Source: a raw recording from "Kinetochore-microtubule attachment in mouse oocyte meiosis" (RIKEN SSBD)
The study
The authors ask how the stability of kinetochore-microtubule attachments is regulated during meiosis I in mouse oocytes, considering Aurora B/C kinase, PP2A-B56 phosphatase and the stretching of bivalents.

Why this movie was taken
It is one recording of a set comparing oocytes expressing mNeonGreen-Nsl1, PP2A-B56ε-mNeonGreen or a PP2A-B56ε-mNeonGreen-Nsl1 fusion. Nsl1 is a kinetochore protein, so the last fusion is presumably meant to place the phosphatase at kinetochores. Which construct this oocyte had is not recorded; the file name lists mNeonGreen-Nsl1 and the B56ε-Nsl1 fusion. Left panel: confocal fluorescence, maximum projection of 17 planes 1.5 µm apart; green is the mNeonGreen fusion, magenta is H2B-mCherry (chromosomes). Right panel: transmitted light, middle plane only. Field 30 µm, 0.068 µm per pixel. 150 frames about 5 min apart, 0 to 744.5 min; the stage at the first frame is not recorded. Six frames are missing and black. Whole-field jumps are probably microscope re-centring. Images are smoothed, gamma 0.8, with one fixed contrast per channel, so a weak channel may show mostly background; bleaching is uncorrected. Projection hides depth. The recording was not selected for what it shows.

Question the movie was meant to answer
How do the chromosomes behave over time in an oocyte expressing one of these fusions, and where is the green signal relative to them?

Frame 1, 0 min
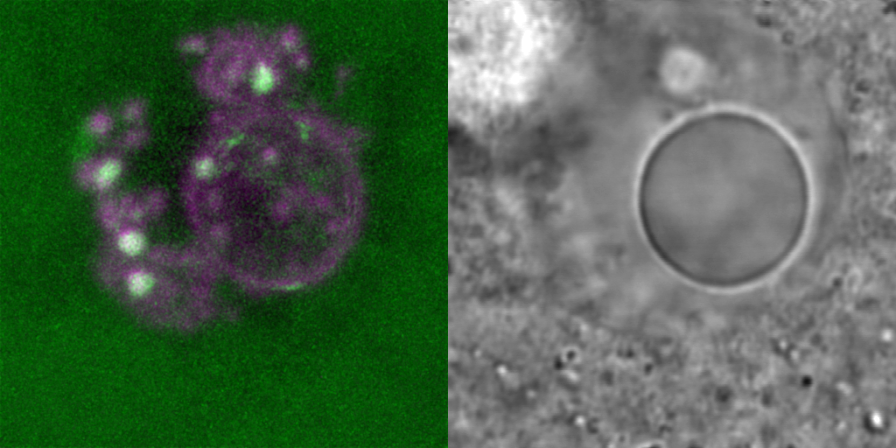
This is a fully grown mouse oocyte still in prophase I arrest, with its nucleus, the germinal vesicle, intact. Transmitted light shows smooth nucleoplasm against granular cytoplasm, a large spherical nucleolus about 11 µm across, and a smaller nucleolus-like body beside it. H2B-mCherry chromatin rims the large nucleolus and extends outward in clumps, resembling the "surrounded nucleolus" arrangement that in other work marks oocytes competent to resume meiosis.

The mNeonGreen fusion is concentrated in a few compact spots on dense chromatin, with short streaks along the nucleolar rim. These are probably clustered centromeres: 20 bivalents carry 40 pairs of sister centromeres, far more than the spots seen. Other H2B-dense spots have little fusion. The diffuse signal is weaker in the nucleoplasm than in the cytoplasm, so much of the fusion probably remains outside the nucleus. Chromosome enrichment fits either Nsl1-containing construct and does not tell them apart.

Normally, the envelope breaks down, bivalents condense, and a spindle pulls homologous kinetochores toward opposite poles. Aurora B/C destabilises faulty attachments; PP2A-B56 opposes it, and bivalent stretching is thought to help stabilise correct ones. The recording can test whether chromosomes align and separate with this fusion present. No spindle attachment is evident yet.

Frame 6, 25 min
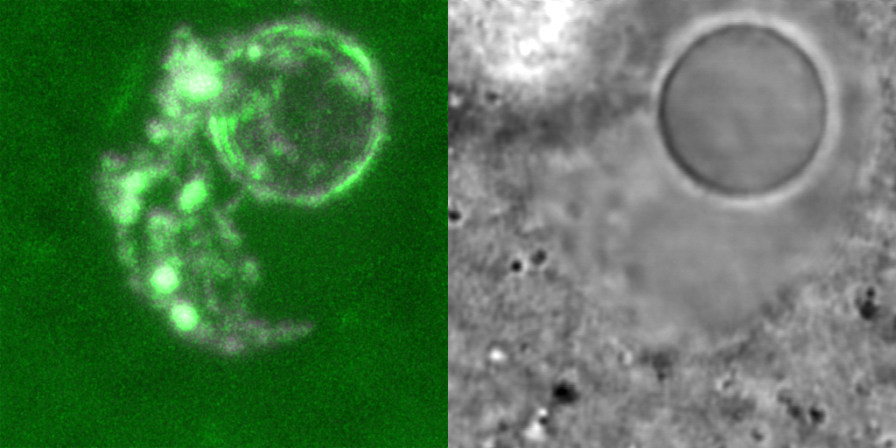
The oocyte is resuming meiosis: between 15 and 25 min a large pool of the mNeonGreen fusion moves onto the chromosomes, after little change in the first 15 min. Centromere-like clusters brighten first and most, nucleolar-rim streaks lengthen into arcs, and by 25 min the fusion also decorates much of the remaining chromatin. Meanwhile the diffuse signal in the nucleoplasm climbs from about 0.7 to 0.9 of that in the cytoplasm, so the cytoplasmic pool is probably entering the nucleus and binding. The cytoplasm itself shows no clear loss, which is unsurprising because it is so much larger; a burst of new protein therefore cannot be strictly excluded, though 10 min is short for one.

The likely cause is Cdk1 activation making the nuclear envelope leaky at the start of its breakdown; faster import or newly opened binding sites could contribute. Organelles still stay out of the smooth nuclear area, although its outline is growing irregular, and the large nucleolus remains sharp, so full mixing has not occurred. H2B-marked chromatin is drawing into more distinct clumps and strands, consistent with early condensation. Binding beyond centromeres means that the fusion is not yet an exclusive kinetochore marker.

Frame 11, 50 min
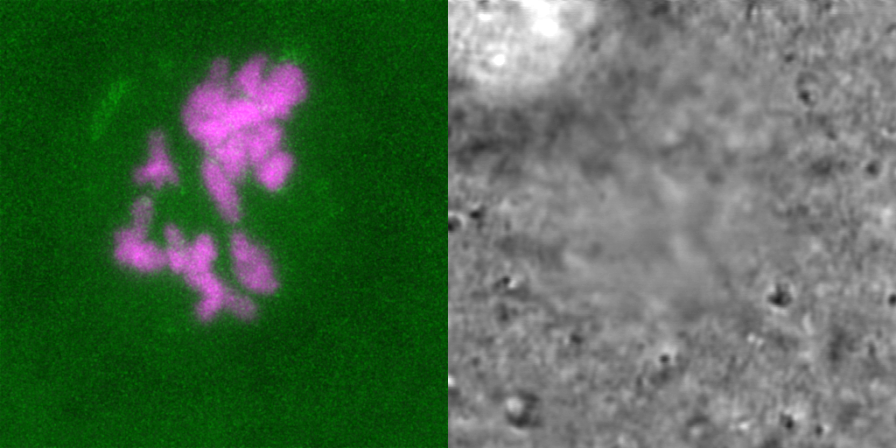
The oocyte undergoes nuclear envelope breakdown: the nucleolus shrinks from about 11 to 6 µm by 30 min and is gone by 35 min, while organelles progressively blur the smooth nuclear area. Cdk1-driven phosphorylation probably disassembles both structures. The chromatin on the nucleolar rim closes in with it, from ring to compact mass, and H2B-marked chromatin condenses from strands into thick, smooth bodies, some probably individual bivalents.

The fusion leaves the chromosomes almost as fast as it arrived, falling sharply from 25 to 40 min and barely detectable there by 50 min. At 30 min the diffuse signal in the nuclear region briefly exceeds that of the cytoplasm, then evens out, suggesting release from chromatin followed by mixing through the cytoplasm. Bleaching alone would not spare the cytoplasm. The earlier loading was therefore transient, and active import into a still partly closed nucleus now seems as plausible as leakage. Kinetochore enrichment is not yet evident, nor is chromosome alignment.

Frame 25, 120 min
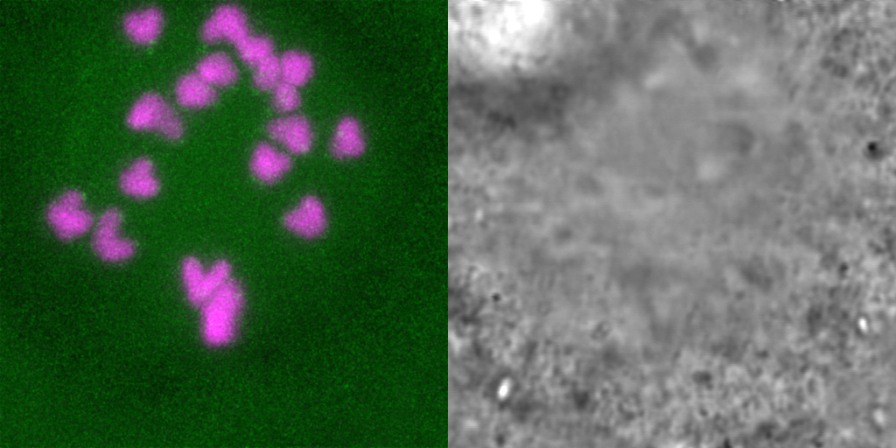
The oocyte has entered prometaphase I. Its bivalents resolve into separate bodies and spread outward, first at the edges of the mass by 75 min and then from the main cluster, which loosens by 110 to 120 min. The H2B-marked chromosomes spread from about 13 to 21 µm across, leaving the centre nearly empty. Organelles also withdraw around a widening smooth zone, probably occupied by a growing microtubule ball. The diffuse fusion signal becomes brighter inside this zone than in the cytoplasm around it, from about 55 min, and by 115 min fills a nearly round area roughly 24 µm across; the fusion may bind spindle material, or simply fill space that organelles have left. Tubulin is unlabelled, but in other mouse oocytes such a ball carries bivalents outward along its surface before they form an equatorial belt (PMC12457643).

Several bivalents shorten into hearts or Vs whose two tips face the centre. Mouse centromeres lie near chromosome ends, so these tips are probably homologous kinetochores facing the microtubules, with the chiasma-linked arms outside. Faint fusion puncta appear at some inner tips from about 95 min and clearly outnumber background specks by 115 to 120 min, consistent with early kinetochore loading. Stretching across two poles and stable attachment are not yet evident.

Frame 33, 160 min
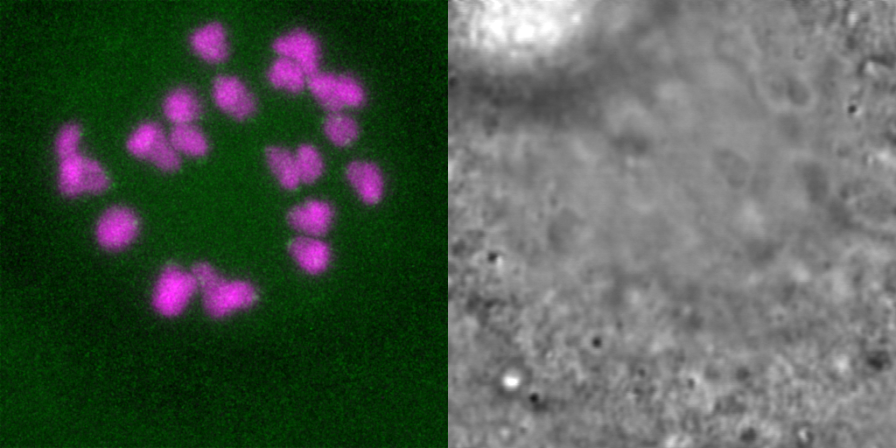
The bivalents are still in prometaphase I and are being repositioned around the presumed microtubule ball, not pulled apart. From about 135 min one separates from the cluster at the edge nearest the granular cytoplasm and moves sideways along the chromosome ring. The rest of that cluster, which projected outward, folds in against the ring by 155 to 160 min. The H2B-marked array thus rounds up, shortening along its former long axis from about 23 to 19 µm, while its centre stays clear. Sliding along microtubule surfaces, perhaps with lateral kinetochore contacts, would explain this.

The organelle-poor zone filled by diffuse fusion is meanwhile turning from round to oval, from about 23 by 20 µm at 130 min to 27 by 19 µm at 160 min. This is the first hint that the presumed ball is elongating into a bipolar spindle, about 2 h after nuclear breakdown, as in other mouse oocytes (PMC12457643); part of the zone still lies outside the field.

Fusion puncta recur at bivalent tips, now well above background in number, strengthening the case for kinetochore loading. Some tips point along the ring, so bivalents are probably still reorienting. They show no common axis or consistent elongation, so bipolar tension is not evident.

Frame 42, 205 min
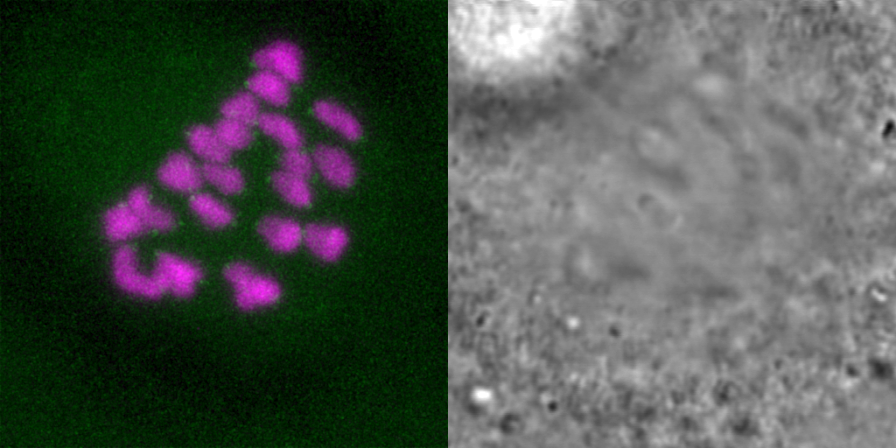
The bivalents are becoming organised along a shared axis as the presumed microtubule ball becomes a bipolar spindle. From about 170 min the H2B-marked ring flattens in one direction: its width falls from about 19 to 13 µm while its length stays near 20 µm, and the empty centre shrinks. Bivalents on one side close up into a nearly straight row by 200 min. Many now look longer and narrower, roughly parallel to each other and across that row, as expected if homologous kinetochores begin to face opposite poles.

The zone of diffuse fusion, which follows the organelle-poor area, is now about 28 by 18 µm, with its long axis across the row and parallel to many bivalents. A belt gathering around the equator of an elongating spindle would give this geometry. Tilting of an already formed spindle would also lengthen the zone but should not narrow it, so it is at most part of the explanation.

Fusion puncta appear at more bivalent tips, and close to half of the bivalents carry one at each end by 205 min, which supports kinetochore loading. Their axes agree only loosely, so bi-orientation is just beginning. Alignment is incomplete: several bivalents remain off the row, and one hook-shaped body near its end is still bent.

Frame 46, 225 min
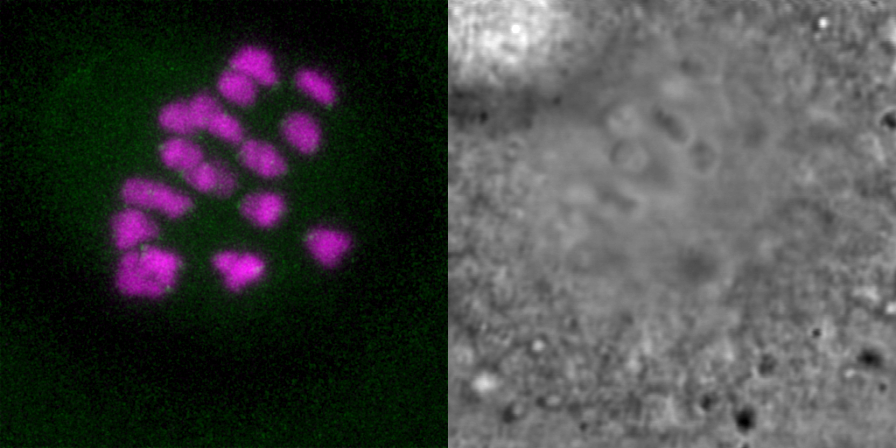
The oocyte remains in prometaphase I, its bivalents shuffling relative to one another rather than settling onto a metaphase plate. The nearly straight row seen at 200 to 205 min loosens into smaller groups, so it was a transient arrangement, and the H2B-marked array does not narrow further. One bivalent at the side opposite the row becomes more isolated as its former neighbour moves inward, the gap between their centres growing from about 3 to 5 µm.

Many bivalents nevertheless keep roughly parallel long axes across the array, as expected if a spindle axis is forming while attachments are still being made and corrected. Others lag: one shows a C shape from 210 to 215 min, its two fusion-marked tips facing the same side, and the open hook at the array's end closes into a compact mass by 225 min, through folding, rotation or overlap in projection.

Fusion puncta recur at bivalent tips from 210 to 220 min, strengthening the case for kinetochore loading. They fade by 225 min along with the whole-field signal, so this is not evidence of kinetochore release.

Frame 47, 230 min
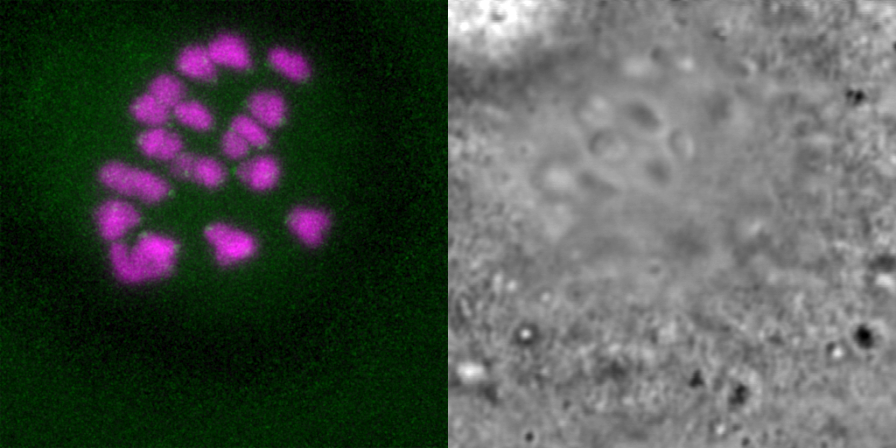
The oocyte is still in prometaphase I, and its bivalents keep shifting individually with no plate forming. On the side opposite the former row, one bivalent moves about 1.5 µm relative to the array toward two neighbours, and these now sit close together. One of them, a single ellipsoid at 225 min, now appears as two adjoining bodies, either bivalents previously overlapping in depth or two lobes of one that has turned. Such independent movement probably reflects continuing capture and release by microtubules.

The compact mass at the array's end reopens into a hook, so its closure at 225 min was reversible, more likely rotation or overlap than lasting folding. Fusion puncta mark its inner side.

Puncta are also visible again at most bivalents as the diffuse fusion signal recovers, supporting the view that the dimming at 225 min was not kinetochore release. One tip punctum stays with its bivalent through the move, as a kinetochore should. About half of the bivalents now carry a punctum at each end, and these pairs share a direction close to the long axis of the organelle-poor zone, so part of the set is probably bi-oriented before it is aligned. The rest show no such pair, and tension itself is not measured.

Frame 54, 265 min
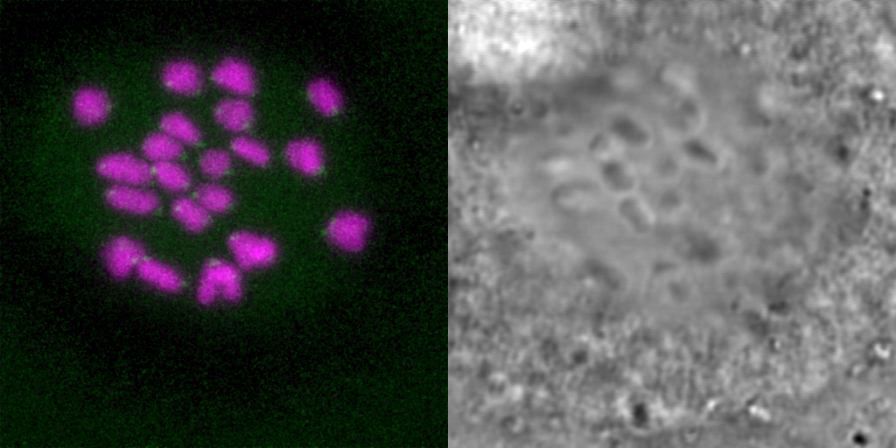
The bivalents are becoming bi-oriented while still scattered along the spindle, with no plate forming. Fusion puncta now mark opposite ends of roughly 14 of the 20 or so bodies, and these pairs lie nearly parallel to each other and to the long axis of the diffuse fusion zone. Homologous kinetochores on most bivalents therefore probably face opposite poles.

The H2B-marked array meanwhile spreads mainly along that same axis, from about 16 to 22 µm, while its width across the axis changes little, and another group occupies its projected centre. One bivalent leaves the former row and moves about 4 µm outward, mostly from 235 to 255 min, then slows. Microtubule-driven sliding toward a pole probably explains such movement. The fusion zone keeps its length of about 24 µm, so spindle tilt is an unlikely cause.

As crowding eases, about 20 bodies can be counted, the number expected if homologues remain joined. The earlier "hook" was probably two neighbouring bivalents: by 250 min it resolves into a rod and a V. The adjoining bodies opposite the former row also separate, favouring overlap. The scattered positions and the V argue against stable alignment of the whole set.

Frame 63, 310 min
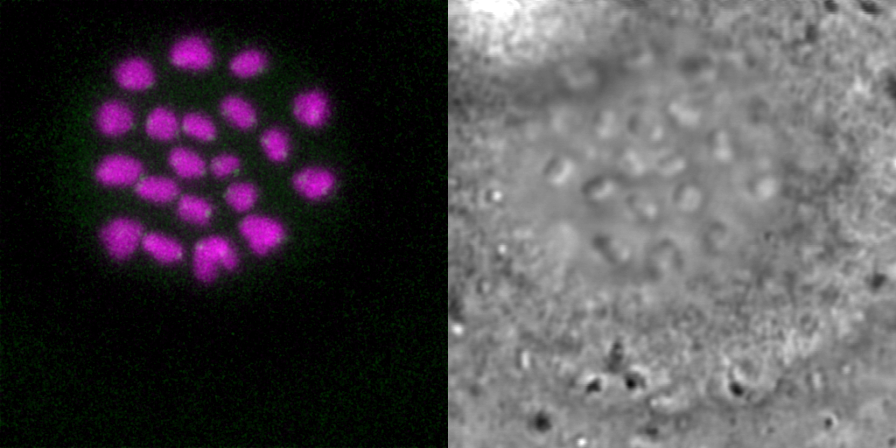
The bivalents gather from positions scattered along the spindle into a compact, evenly spaced array, probably a metaphase I plate taking shape. It shortens from about 22 to 17 µm, and exactly 20 separate H2B-marked bodies can be counted at 310 min, so homologues remain joined. The outliers toward the two ends come in first: one joins its neighbours at the rim by 275 min, and another moves inward between 280 and 290 min, then partly back out. Microtubule-driven congression probably explains this. Overlapping neighbours then separate by 310 min.

From 280 min fusion puncta lie at opposite ends of most bivalents, up to 18 of 20, and point almost exactly the same way, along the long axis of the diffuse fusion zone. This is strong evidence that homologous kinetochores face opposite poles, so bi-orientation is nearly complete as the plate forms.

Between 300 and 310 min the projected distance between paired puncta drops from about 2.3 to 1.7 µm, bodies look rounder and the fusion zone shortens toward 19 µm. The spindle is therefore probably turning toward the line of sight, and transmitted light, taken in one plane, shows more bivalents together, which favours a sheet over a deep shell. True bivalent stretch cannot be judged. The puncta persist at 310 min as the diffuse signal dims.

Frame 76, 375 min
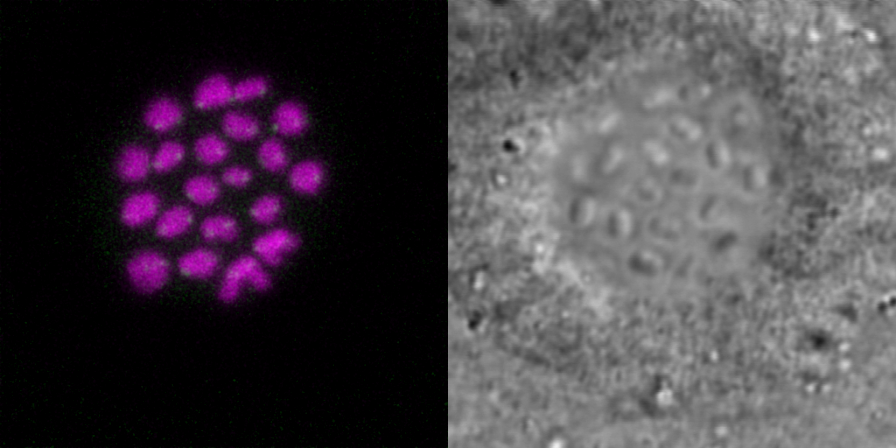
The bivalents settle into a tighter, rounder, more evenly spaced metaphase I plate, seen increasingly end-on. The H2B-marked array narrows from about 16 to 14 µm, two nearly touching neighbours separate by 355 min, and the outlier at the rim draws in by 365 to 375 min. Nearly all bivalents now show in the single transmitted-light plane, within a clear, round, organelle-poor zone, which strengthens the case for a flat sheet over a deep shell.

All 20 bodies remain, and neighbours largely keep their places, so large-scale shuffling has given way to small adjustments. Nearly every bivalent carries fusion puncta and most carry two, which keep one shared direction throughout. Their projected separation falls from about 1.9 to 1.3 µm by 365 to 370 min while the shared direction swings by roughly 30 degrees. All bivalents doing this together means that the spindle as a whole is tipping, bringing its poles close to the line of sight; individual rotation is not needed. The puncta have grown no weaker as the diffuse cytoplasmic signal faded, as expected of protein held at kinetochores.

The V-shaped bivalent keeps puncta near its bend while its arms point outward, plausibly arms lying outside the spindle. Homologues have not separated, and tension remains unmeasurable from this angle.

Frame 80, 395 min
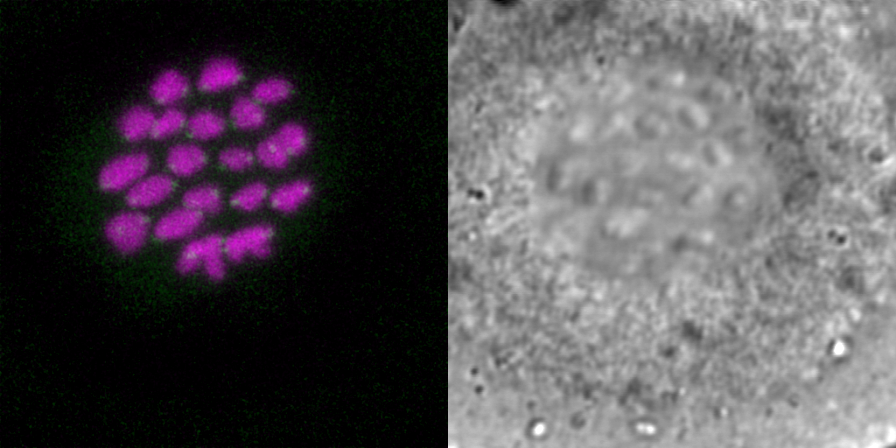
The metaphase I spindle is probably tipping back from its nearly end-on view, showing again that most bivalents share one axis, as expected if they are bi-oriented. From 380 min onward many H2B-marked bodies lengthen in the same direction, one at the rim growing from about 2.8 to 4 µm, while neighbours keep their relative order. A common tilt explains this better than 20 independent rotations. It also fits the single transmitted-light plane showing fewer bivalents crisply by 395 min.

Fusion puncta sit at opposite ends of most bivalents, and their projected separation grows from about 1.6 µm at 375 min to 2.2 µm at 395 min with their shared direction kept. This regains the spacing seen before the spindle turned end-on, so it need not mean new stretching, although some real stretch could be hidden in it. Homologous kinetochores thus still face opposite poles, as they did when the plate formed. Not all bodies conform: one at the rim remains round. Beside the V, another bivalent shows two lobes on its outward side, plausibly arms splayed off the spindle.

Two neighbours come to overlap at one edge while a touching pair separates elsewhere, small shifts that tilt could produce. All 20 bodies remain, so anaphase has not begun.

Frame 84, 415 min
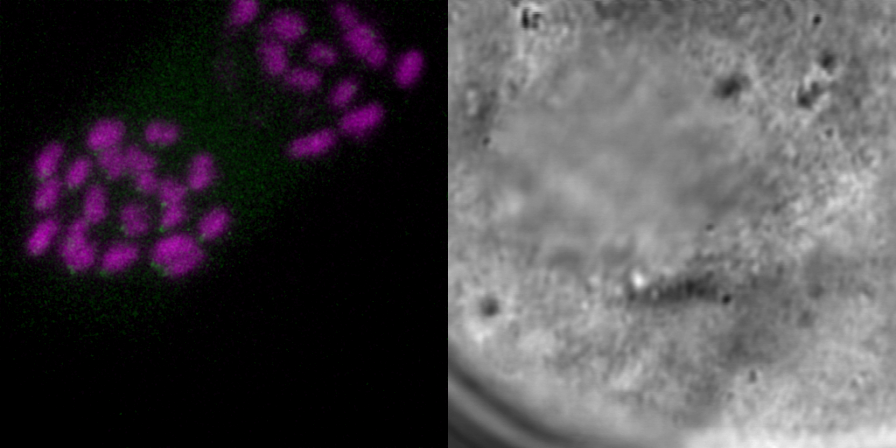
The oocyte enters anaphase I: all 20 bivalents still look joined at 400 min, but by 405 min they have nearly all split into paired bodies. Two H2B-marked sets then part, their projected centres about 11 µm apart at 410 min and at least 16 µm at 415 min. They move along the axis the bivalents shared, confirming that most were bi-oriented. Such synchrony probably reflects APC/C activating separase, which cleaves arm cohesin, while spindle forces pull homologues apart.

At 410 min both sets are still in view, and fusion puncta lie on the outer, poleward side of most chromosomes in each, as kinetochores pulled by microtubules should. The diffuse fusion zone stretches out with the spindle and is clearest between the sets at 415 min, perhaps bound to the spindle or simply filling organelle-poor cytoplasm.

About 40 separate bodies can be picked out at 410 min, the number expected if 20 pairs of homologues have separated into dyads with sister chromatids still joined. The sets touch in projection there, so an exact 20 to 20 division cannot be read. No clear laggard is seen, but at 415 min a faint H2B patch lies near the set that partly leaves the field, so accurate segregation is unproven. No polar body is visible yet.

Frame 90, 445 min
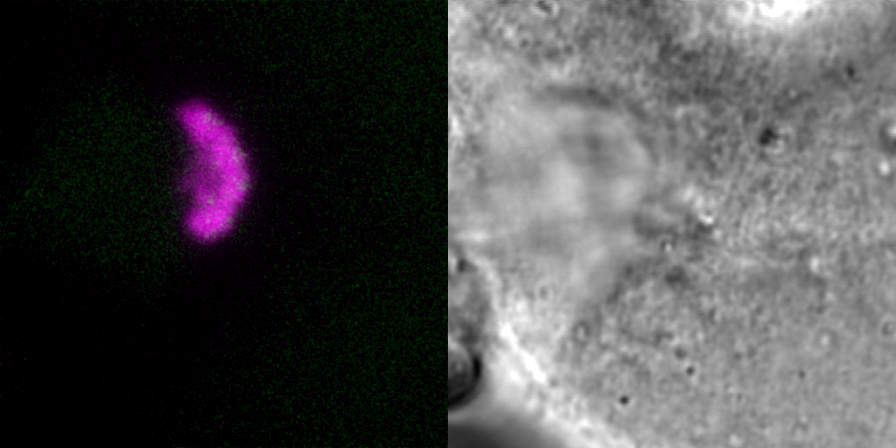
The oocyte passes from late anaphase I into a telophase-like state. The two dyad sets are about 20 µm apart by 420 min, and then one leaves the field. The remaining set comes fully into view, so the earlier faint H2B patch was probably its dimmer members; no laggard shows between the sets at 420 min. Its separate dyads press together from 420 to 430 min and merge into a dense crescent by 445 min, as expected when falling Cdk1 activity lets chromosomes cluster.

The mass stays about 10 µm long but narrows from 10 to 5 µm, much of it probably the disc turning edge-on. Its hollow side faces the diffuse fusion signal in the presumed spindle midzone. Fusion specks lie mainly toward the convex, poleward side, consistent with leading kinetochores.

This set faces deep granular cytoplasm, so it is probably the set retained in the egg. A cell margin borders the clear zone, but neither a completed furrow nor a polar body can be identified.

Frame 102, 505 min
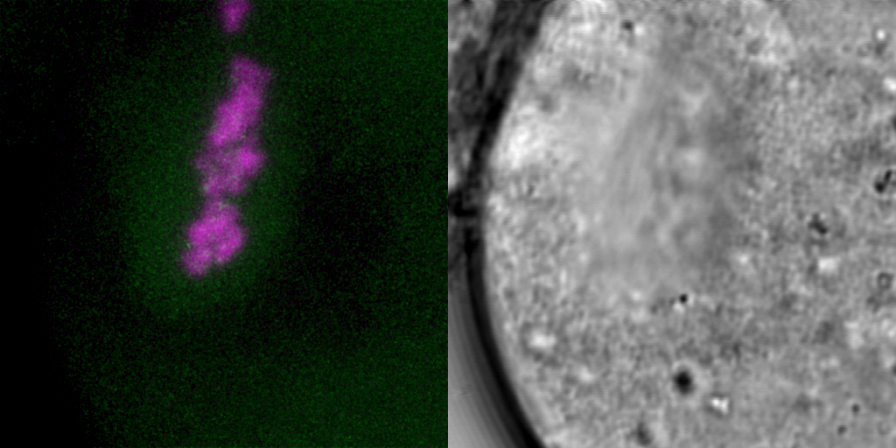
The egg passes from telophase I toward meiosis II: its clustered dyads open out again without first forming a visible nucleus. The H2B-marked mass stays compact, about 10 µm long, until 465 min, shows a paler centre at 475 min and resolves into separate bodies from 485 min. It then lengthens quickly, to about 15 µm at 495 min and over 18 µm at 505 min, with one body apart at an end. Rising Cdk1 activity and microtubule pushing probably drive this; turning of a disc or belt could add length. In other mouse oocytes interkinesis likewise lasts about 40 min before chromosomes individualise for meiosis II (PMC6680117), so the pace is ordinary.

The diffuse fusion signal, first on the hollow side only, now flanks the chromosomes on both sides within the organelle-poor zone, while granular cytoplasm fills in beneath the cell margin. The midzone is probably giving way to a second spindle; whole-field brightening at 505 min is a separate matter.

A smooth margin now encloses this set, consistent with completed cytokinesis, but no polar body is identifiable. Fusion puncta on the mass, concentrated on the convex side around 465 min, remain on the opening dyads in numbers well above background, so kinetochores probably keep some of the fusion between the divisions. They do not show alignment.

